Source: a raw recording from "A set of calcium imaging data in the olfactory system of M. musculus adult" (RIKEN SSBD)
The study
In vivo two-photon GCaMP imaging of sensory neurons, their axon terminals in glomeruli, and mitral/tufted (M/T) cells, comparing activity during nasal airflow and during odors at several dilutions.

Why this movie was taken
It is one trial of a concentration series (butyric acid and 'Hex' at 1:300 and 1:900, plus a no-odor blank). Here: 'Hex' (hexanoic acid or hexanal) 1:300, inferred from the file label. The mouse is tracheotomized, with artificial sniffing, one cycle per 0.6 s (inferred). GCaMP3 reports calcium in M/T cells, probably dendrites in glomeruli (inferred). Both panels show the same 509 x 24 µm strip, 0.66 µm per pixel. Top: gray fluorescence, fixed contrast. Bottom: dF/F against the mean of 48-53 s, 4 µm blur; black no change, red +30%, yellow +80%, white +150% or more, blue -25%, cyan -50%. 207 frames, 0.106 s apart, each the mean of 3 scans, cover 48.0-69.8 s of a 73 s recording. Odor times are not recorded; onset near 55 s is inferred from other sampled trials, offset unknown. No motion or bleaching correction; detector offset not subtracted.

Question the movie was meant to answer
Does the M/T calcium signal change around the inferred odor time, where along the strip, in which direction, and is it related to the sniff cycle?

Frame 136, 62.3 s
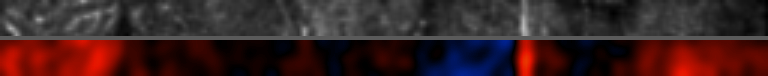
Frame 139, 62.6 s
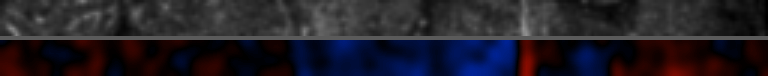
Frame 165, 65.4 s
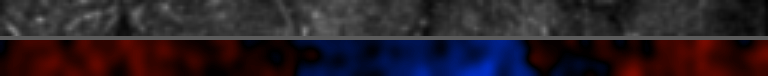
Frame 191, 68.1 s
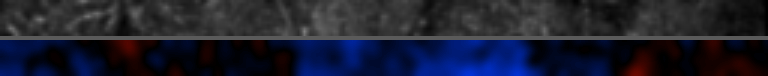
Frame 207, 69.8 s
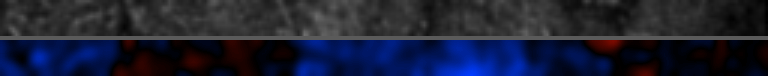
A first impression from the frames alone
Post-odor depression fills a sharp domain that does not match the odor response. Seen in frames: from about 62.6 s to the end, the central patch (weak response, at most about 19%) and the core (over 100%) are depressed by similar amounts, about 4-11% and 9-14%, over a domain of about 150 µm with abrupt edges. The depression shows no recovery in nearly 8 s. The notes report it at both dilutions and not in the blank. Inference: adaptation caused by each cell's own firing should scale with the response, and it does not. A shared inhibitory field, several glomeruli with adapted axons, or a local vascular change that absorbs light could cover such a domain. A caution: the central patch already looks low in most sampled frames from 52.3 s, so part of its fall may be earlier drift.

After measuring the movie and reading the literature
Odor leaves some glomeruli dim and less rhythmic
In both trials of one odor in one mouse, two neighboring patches of olfactory bulb stayed dimmer for about seven seconds after the inferred end of the odor and lost much of their sniff-by-sniff rhythm, although one had answered the odor strongly and the other weakly.

What could not be tested comes first: there is no calcium-independent channel, no imaging of sensory axons, no receptor block and no odor trace. The cause is therefore open. One test also went against a general rule, as given below.

Olfactory glomeruli carry a rhythm even without odor, because each artificial sniff moves air over sensory neurons. The finding asks why, after the inferred end of Hex, a sharply bounded stretch stays dim although its two parts answered very differently.

The dimming is real in 2 of 2 Hex trials: 11-13% in the central patch and 23-27% in the core (offset-reduced gray; about half that in the color panel), outside the range of change seen in the one blank. Linear drift and lateral motion do not explain it. The outer edges are sharp, but the stretch is not one even domain: the core falls about twice as far as the patch, with a step where the response steps, and the two had nearly opposite sniff phase before odor. They are best read as two adjacent units.

The mismatch with response is real but overstated. Across Hex columns, strong responders do fall more (-0.72, -0.77). The exceptions are the flank, which responds like the core but falls only about 6%, and the patch, which answers butyric acid about four times more strongly yet does not fall after it. Slow tails after butyric acid weaken this comparison.

The rhythm adds something. After Hex the sniff-locked swing drops to 0.49-0.59 of its former size in the patch and 0.15-0.24 in the core, in both panels, against 0.95-1.23 and 0.75-1.36 in the blank; left-middle is unchanged in the same frames. Pure absorption would shrink mean and rhythm alike. Over all odor trials, 8 of 10 region-trials that dimmed over 5% also lost rhythm. But the flank dimmed twice without consistent rhythm loss, and 3 of 11 region-trials lost rhythm without dimming, all in butyric acid 1:300. Column by column, the fall follows lost rhythm in both Hex trials (0.84, 0.89) but not in butyric acid (-0.06, 0.25). So the link is seen for Hex and is not a law.

I infer reduced ongoing activity in two units for at least about seven seconds. Indicator nonlinearity could exaggerate the rhythm loss, and adapted axons and local inhibition both fit. Averaging, clipping and smoothing could not create it.

The probable source (Iwata et al. 2017, inferred) could not be read. The nearest opened paper, PMC13066794, reports suppression of responding M/T glomeruli for seconds after odor. What remains is the rhythm loss and the mismatch with response, in one mouse and one strip: a modest new case of a known kind.

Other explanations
1. One shared inhibitory field over about 150 µm (8%). For: joint sharp outer edges. Against: two plateaus, opposite pre-odor sniff phase, co-responding flank mostly spared. Separate inhibition of each glomerulus is not excluded.

2. Adapted sensory axons in each glomerulus (about 43%). For: glomerulus-like edges, odor-specific. Against: small net patch response to Hex, larger response to butyric acid without a fall. Input hidden by inhibition could reconcile this; not measured.

3. Vascular change or absorption (6%). For: slow and local. Against: a pure attenuator predicts rhythm ratios of about 0.87-0.89 in patch and 0.73-0.77 in core; seen 0.49-0.59 and 0.15-0.24. A small added component is not excluded, and it could explain the flank's 6% fall without rhythm loss.

4. Bleaching, drift, motion or focus (4%). Against: Hex only, neighbors flat or raised, outside the blank null, no lateral shift. Core texture does change (0.91, 0.89; process 0.74, 0.60); local dimming explains this, but a local focus change there is not excluded.

5. Calcium extrusion or indicator undershoot after each cell's own response (about 10%, mainly core). Against: flank nearly spared; patch falls after a small response.

6. Slow positive tails hiding a fall. After butyric acid the core is +12 to +46% and the left region over +100%, so 'no fall' there is weak evidence. This also weakens the patch comparison between odors.

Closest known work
Nearest: PMC13066794 (opened, passages): awake-mouse M/T glomerular dendrites, two-photon GCaMP6f; OFF responses anticorrelated with ON responses, including suppression of ON-responding glomeruli for seconds after odor. Same: lasting post-odor suppression. Left as new, in the passages read: loss of sniff-locked amplitude, and neighboring units whose fall is out of proportion to their response. The latter partly departs from a simple inverted image.

PMC8059884 (opened, passages): suppressive M/T responses nearly always accompany a fall in glutamate, possibly from OSN adaptation, receptor inhibition or less external tufted drive. Same: loss of ongoing drive. Differs: analysed to 500 ms after odor, not a lasting after-effect.

PMC13116878 (opened, passages): glomerulus-specific basal activity depends on OSN firing and airflow. Differs: no short after-odor loss in the passages read.

PMC4585128 (opened; Methods passage in a check, abstract opening): habituation after 30 s odor, attributed by its title to reduced peripheral input. Differs: tests later odor responses, not baseline.

PMC3610170 (opened, passages): sniff-by-sniff habituation of M/T glomeruli during odor. Differs: no after-odor rhythm loss in the passages read.

PMC4463813 and PMC7378796: seen in search lists only, not opened.

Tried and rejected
- Linear drift, lateral motion: rejected.
- Pure absorption: mean and rhythm fall by very different factors.
- Scatter from core as whole cause in the patch: rejected by opposite pre-odor phase.
- Single even domain: rejected by two plateaus.
- 'Does not scale with response': too strong across columns (-0.72, -0.77), though weak in percent terms within core plus flank (-0.23, -0.21).
- My own rule 'depth follows lost rhythm' as a general law: not reproduced in butyric acid columns (-0.06, 0.25); kept for Hex only.
- 'The flank is spared for lack of rhythm': weakened. Its Hex rhythm is low, but it still dims 6%, and rhythm per cycle fell in Hex900 (8.3 to 6.0%, p 0.03) and not in Hex300.
- Having rhythm to lose is not sufficient: left (13-14%) and left-middle keep theirs after Hex.
- Display and processing. Black clipping: no patch or core pixel below gray level 2 after odor. Three-scan averaging still samples each 0.6 s sniff about 5.6 times, equally before and after, so it cannot create the rhythm loss. Smoothing blurs edges. The excerpt ends at 69.8 s, so duration is a lower bound. Color panel agrees but comes from the same scans, so it is not independent.
- Gray saturates at some pixels (up to 18% of frames), so gray odor responses are underestimates; post-odor values are unaffected.
- The blank is at another brightness scale; only relative values used. Its patch rhythm rose slightly (17.9 to 20.7%, p 0.03), and its core varied widely, showing spontaneous change over seconds.
- Final rise of smoothed traces in a check is edge padding; ignored.

